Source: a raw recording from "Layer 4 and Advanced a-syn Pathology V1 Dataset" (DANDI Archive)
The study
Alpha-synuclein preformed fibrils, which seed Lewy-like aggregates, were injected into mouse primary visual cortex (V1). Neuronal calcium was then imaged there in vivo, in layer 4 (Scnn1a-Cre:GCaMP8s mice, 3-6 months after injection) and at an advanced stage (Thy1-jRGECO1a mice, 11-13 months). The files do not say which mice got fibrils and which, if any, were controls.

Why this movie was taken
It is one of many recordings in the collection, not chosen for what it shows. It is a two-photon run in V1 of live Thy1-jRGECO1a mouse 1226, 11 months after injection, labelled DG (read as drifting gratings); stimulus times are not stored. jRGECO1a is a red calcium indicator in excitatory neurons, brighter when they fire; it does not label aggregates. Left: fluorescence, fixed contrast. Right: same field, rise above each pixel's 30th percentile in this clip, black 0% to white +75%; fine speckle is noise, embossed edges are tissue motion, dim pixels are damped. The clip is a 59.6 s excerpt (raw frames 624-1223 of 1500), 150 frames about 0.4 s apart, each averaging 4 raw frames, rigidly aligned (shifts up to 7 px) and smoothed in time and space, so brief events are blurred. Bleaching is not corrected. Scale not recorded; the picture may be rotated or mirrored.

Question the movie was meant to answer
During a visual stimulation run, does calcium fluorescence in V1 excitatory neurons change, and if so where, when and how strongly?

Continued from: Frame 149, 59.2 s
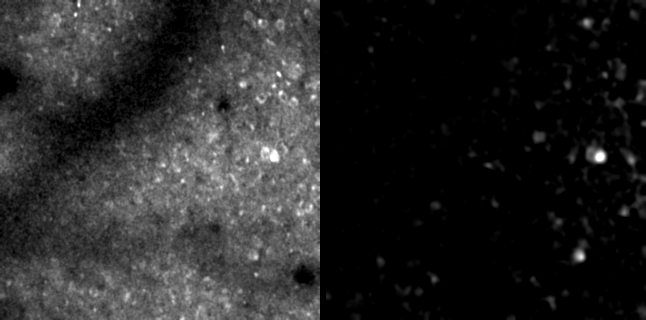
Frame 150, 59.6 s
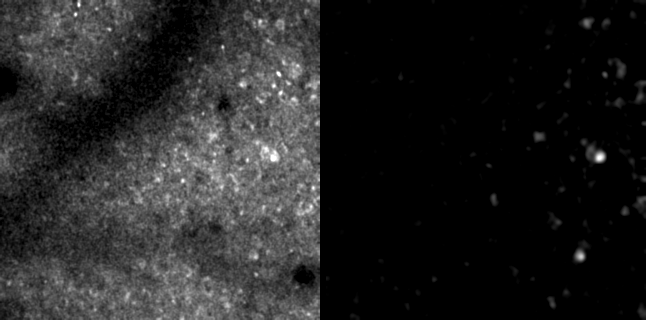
The far-side neuron's long calcium rise is probably starting to decline as the rest of the network settles. Its saturated core shrinks while its position and outline hold, which fits slowing spikes and calcium clearance, although saturation still hides part of the fall. The ring-shaped cell touching it dims further.

The second soma, deeper in the far-side tissue, also keeps its place and loses only a little signal, so these two neurons are the last clearly active ones.

The remaining haze is gone, and the small edge neighbour, at the ceiling until about 58 s, has almost disappeared. The raw tissue dims slightly further, as in the earlier neuropil troughs, and the cells and spots keep their places; the blur of some far-side rings fits the greater noise of this last frame, which is averaged with fewer others. A depth shift is not needed to explain it. The clip ends with sparse somatic activity and no clear new recruitment; whether a stimulus had just ended cannot be told without its times.

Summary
Excitatory neurons in V1 admit calcium through voltage-gated channels when they spike, and jRGECO1a brightens until that calcium is cleared. Over 59.6 s this network worked through small, changing groups of cells separated by near-silent spells (16.0, 28.0-28.4 and 32.0-32.4 s). Some somata rose and fell within a second or two, probably after short bursts, such as the near-edge soma at 33.6-35.2 s. Others stayed raised longer, including a mid-field ring (47.6-53.6 s) and a far-side neuron saturated from 56.4 to 58.8 s. The neuropil brightened and dimmed across the whole field by roughly 12-20%, with peaks near 14, 18.4, 22.4, 26.2, 29.4, 34.4, 38.4, 42.4, 46.8 and 50.4 s, close to every 4 s. From 0 to 41 s the anatomy stayed fixed through these swings, so they are mainly calcium signal. The imaged plane did move later: it left its first depth at 41.6-45 s, settled at a new one by about 48 s, and stepped again at 56.4 s. Exchanges of active cells around those times were partly different structures entering focus.

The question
Answered for change, place and time; not proven for visual drive. Sparse, scattered somata on both sides of the vessel band rise at different times, some beyond the +75% display ceiling, while neuropil changes are weaker but shared. The best evidence is cells whose outlines persist as their signals change: 11.2-13.2, 22.4-23.2, 33.6-35.2, 36.0-37.6 and 58.8-59.6 s. The 15.6 s frame shows one strong cell in near-silent tissue; 22.4 s shows several with haze. Two observations suggest the gratings drove part of this. The neuropil follows a period of about 4.0 s, and two other grating runs, one from this mouse and one from another, show the same period at nearly the same phase from the start of their files (within 0.3 s). The spontaneous run examined does not, but neither do two further grating runs, so visual drive is probable rather than shown. Stimulus times are missing, true peaks are hidden by the ceiling, and without treatment nothing can be said about alpha-synuclein.

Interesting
First, the 4 s neuropil rhythm. Gratings evoke reliable, widely coherent neuropil responses in mouse V1 [PMC5519560], so each cycle may be one stimulus presentation; a rhythm of arousal or running would not be expected to share its phase across mice. I am confident of the rhythm, moderately of its cause. Stimulus timestamps and a blank-screen run would test it.

Second, single cells kept opposite phases. The crescent-shaped cell beyond the vessel band peaked near 12.4, 15.6, 27.6, 35.6 and 39.6 s, when the neuropil was low, whereas the far-corner cell peaked near 18.8, 22.8, 26.8 and 30.8 s, near or just after neuropil peaks, and again near 46.0, 50.6 and 54.8 s. They may prefer different stimulus phases or directions, or the first may be released from inhibition. I am confident of the times, not the reason. Tuning curves and recordings from inhibitory neurons would test it.

Third, a few neurons stayed raised for seconds (47.6-53.6 and 56.4-59.6 s). This could be sustained visual drive, spontaneous firing or hyperexcitability; the second began as the plane shifted, so its size is uncertain. Two adjacent neurons on the far side of the vessel band also peaked in turn (45.2-46.4 s), suggesting separate inputs despite their closeness, but I saw this order once. Stimulus-aligned repeats, unsaturated traces, controls, volumetric imaging and aggregate staining of the same cells would test both.

